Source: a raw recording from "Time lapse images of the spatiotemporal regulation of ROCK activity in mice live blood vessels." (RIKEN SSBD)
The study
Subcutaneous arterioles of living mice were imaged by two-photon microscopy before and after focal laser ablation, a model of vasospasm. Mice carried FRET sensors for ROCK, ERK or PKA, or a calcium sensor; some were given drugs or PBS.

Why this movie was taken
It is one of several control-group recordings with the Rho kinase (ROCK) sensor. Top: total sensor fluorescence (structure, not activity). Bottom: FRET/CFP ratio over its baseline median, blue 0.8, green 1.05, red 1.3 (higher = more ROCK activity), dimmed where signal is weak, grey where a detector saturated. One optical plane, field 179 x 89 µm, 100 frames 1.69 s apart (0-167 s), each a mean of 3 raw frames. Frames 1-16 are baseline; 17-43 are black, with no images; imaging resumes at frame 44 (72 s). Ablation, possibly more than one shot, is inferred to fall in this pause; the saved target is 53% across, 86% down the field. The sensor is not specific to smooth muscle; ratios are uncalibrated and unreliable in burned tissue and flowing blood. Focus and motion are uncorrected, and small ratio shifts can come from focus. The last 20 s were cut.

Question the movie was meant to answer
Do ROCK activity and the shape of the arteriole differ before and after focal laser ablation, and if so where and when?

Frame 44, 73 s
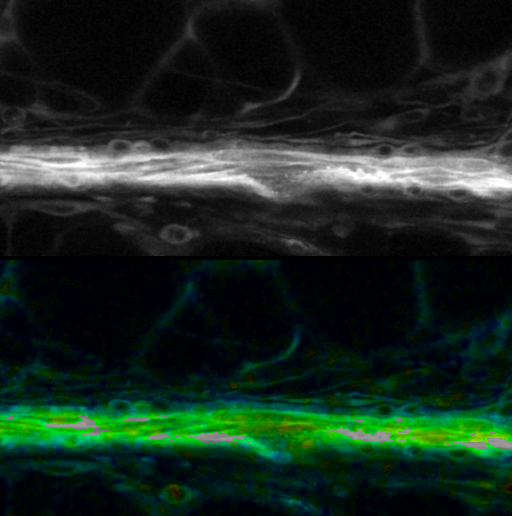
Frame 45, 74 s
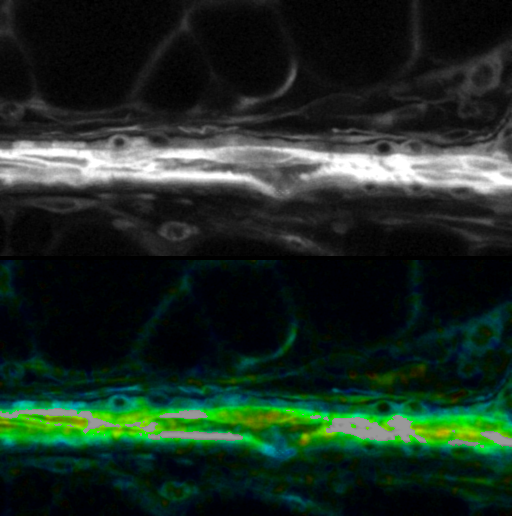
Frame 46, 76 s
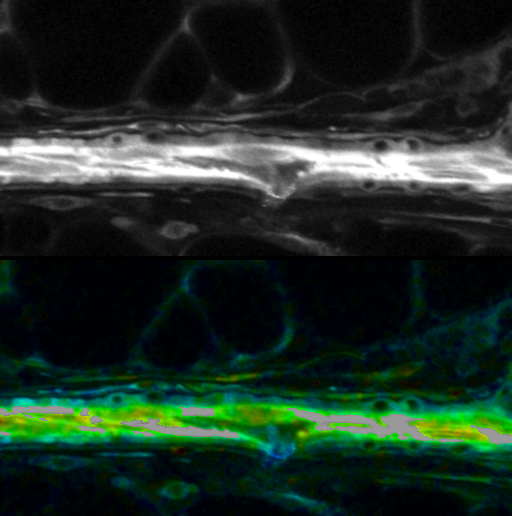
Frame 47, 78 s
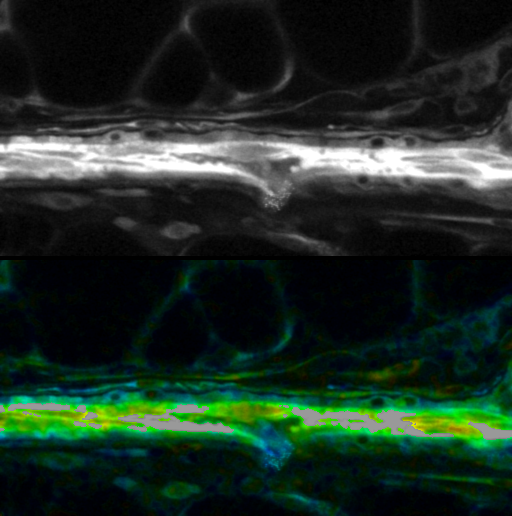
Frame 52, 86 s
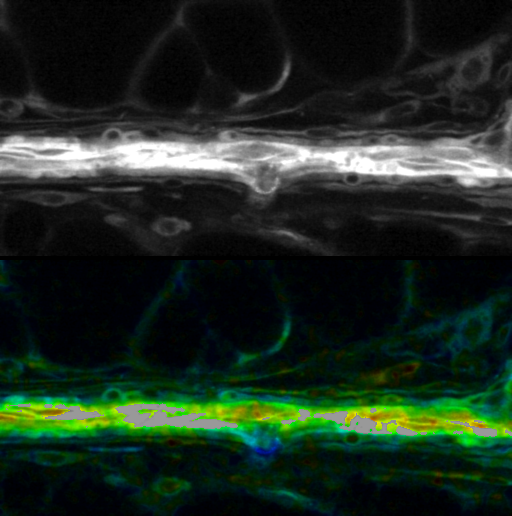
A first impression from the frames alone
ROCK sensor ratio rises after the arteriole has already constricted and stays raised through dilation. Frames: at 73-77 s the vessel is at its narrowest, while readable outer wall is at or about 4% below baseline ratio. The ratio then climbs while the vessel is still shut, is roughly 4-8% above baseline from about 100 s, and remains 4-7% raised at 167 s although calibre has largely returned. Neighbouring fat stays within about 3%. Established: ROCK restrains myosin phosphatase, so higher activity should favour tone. Inference: onset of spasm may depend on calcium, with ROCK following as a slower consequence, or the late rise may sit in endothelium or be driven by stretch and returning flow. The shift is small, and onset was not recorded.

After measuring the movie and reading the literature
ROCK signal keeps rising after arteriole has shut
After laser injury a mouse arteriole is already clamped when imaging resumes, and the ROCK sensor signal in its dim outer wall climbs further while it is narrow, but the inner wall starts at or above normal, nearby tissue rises too, and neither the true order of events nor the cause was recorded.

First, what could not be tested: the start of constriction falls in a 47 s imaging gap, no calcium was measured, and no dead sensor, sham pause or drug movie was examined. Whether ROCK starts after constriction, and why, is untested.

What is seen. When imaging resumes the arteriole is clamped, from about 31-33 um to 11-13 um. Away from the burn, with saturated pixels and their neighbours removed and pixels matched for brightness, dim wall then rises by about 9-10% by the end of the narrow period. Bright inner wall rises less: +0.035 on the left, and +0.026 with an interval touching zero on the right; up to reopening its rise is about 5-6%. Fat stays within 2%. At the end dim wall is still 4-5% up; bright wall is up on the left but not distinguishable from baseline on the right.

The first reader's starting point is narrower than stated. Dim outer pixels begin below baseline, but bright wall begins at +1% (left) and +4% (right). Ratio depends on brightness even before injury, and a closed vessel's thick rim contains different layers from an open one's. One plane, smoothing, frame averaging and a 10 px shift over the first frames could together make the dip and part of the dim rise.

Across 12 segments in 6 movies, dim wall rises while narrow in 11, though trivially in two; bright wall does so in only 5. Other2 and other3 were already drifting upward before injury, and bright left wall in the main movie slightly so; continued, that drift could cover much of those rises. Heavy saturation also affects other2 and other3. Other4 and other6 are the clearer repeats; other4 right is nearly unsaturated and gains about 7% within 30 s. Tissue outside the wall often rises as well, including perivascular strands by 13% in the main movie, so the signal is not specific to muscle. The ratio peaks before or at reopening in both main segments, but after it in 6 of 10 others, so this is not a general rule.

I commit, at about 50%, to a real post-injury build-up of sensor ratio in and around the wall, with sensor delay, layer sampling and drift as live rivals. Calcium first and ROCK in the sustained phase is already published for isolated artery, where phosphorylation at ROCK sites rises only in the tonic component (PMC11959149); other work finds Rho required for constriction (PMC6777979). What remains new is only a live time course, and the source paper, which I could not find, probably plots it. An ordinary, partly repeatable observation; its claim about order cannot be settled here.

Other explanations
Overlapping, so they do not sum to 100%.
1. Sensor delay: ROCK was activated with the constriction and the phosphorylation sensor lagged. Same time course; cannot be separated. About 35%.
2. Layer, focus and averaging: one optical plane, smoothing and 3-frame averaging mix thickened wall with outer adventitia and haze; ratio depends on brightness even at baseline (0.93 dim to 1.02 bright), and the plane shifts 10 px over frames 44-48. About 65% for the early dip; about 30% for most of the later dim rise too, because bright wall rises much less.
3. Saturation masking: likely contributes in other2 and other3 (grey 0.33-0.64 at start) and main right (0.34 at 74-78 s falling to zero); contradicted in main left up to 100 s and in other4 right.
4. Slow ratio drift already present before injury: about 25% overall, higher for other2 and other3; against it, flat fat in main.
5. Tissue-wide injury response or pH and metabolic effect on the fluorescent proteins: surroundings rise in main, other2, other3, other4 and other6; against, fat and upper-right cells in main do not. About 30%.
6. Stretch or returning flow, or endothelium: in the main movie bright-wall ratio peaks before or at reopening in 2 of 2 segments, against reflow as trigger there; but in 6 of 10 other segments (other2, other3, other5) it peaks after, so reflow or stretch is not excluded generally.

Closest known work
Nearest: PMC11959149 (opened): rat tail artery depolarised with high K+. States that the phasic contraction is due to calcium and MLCK, that the sustained one accompanies RhoA/ROCK, and that MYPT1 phosphorylation at the two ROCK sites rises only in the tonic component. Same: contraction first, ROCK signal in the sustained phase. Differs: isolated strips, biochemistry at fixed times, no injury or live imaging. Left as new: only a sensor time course in live injured arterioles, without the calcium half and without onset.
PMC11548655 (opened): ROCK FRET sensor in fibroblasts; raising calcium raises ROCK activity. No vessel.
PMC6777979 (opened passages): myogenic constriction is lost without G12/13-LARG RhoA activation although calcium rises normally. Suggests Rho is needed for constriction there, which speaks against a generally ROCK-free onset.
PMC5183594 (opened passages): calcium-channel-driven sustained force in pig carotid, inhibited by a Rho kinase blocker but titled as not involving calcium sensitization; a counter-example to a simple calcium-then-ROCK rule.
PMC4188025 (abstract only): smooth-muscle calcium FRET imaging in live ear arterioles; no ROCK, no injury.
PMC7383902 (opened passages): intravital biosensor review; no ROCK-in-arteriole passage found.

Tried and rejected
Dropped: a general claim that ratio peaks just before reopening. It holds in 2 of 2 main segments but fails in 6 of 10 others (other6 right has no defined reopening). Dropped: calling the first value 'at or below baseline' in general; it is 5 of 12 (dim) and 4 of 12 (bright) below. Whole-frame brightness bins mixed burned and healthy tissue, so segments excluding the burn were used. Isolated diameter spikes (main about 127 s, other3, other5) are segmentation errors. Other6 right never met the narrow-period criterion (0 frames, so only its first three frames were compared) and its T 90-130 pixels mix with strongly rising surroundings (+10-20%). Other5 narrow periods are only 10-15 s and changes there are under 1%. Hexamethonium and calcium movies were not opened.

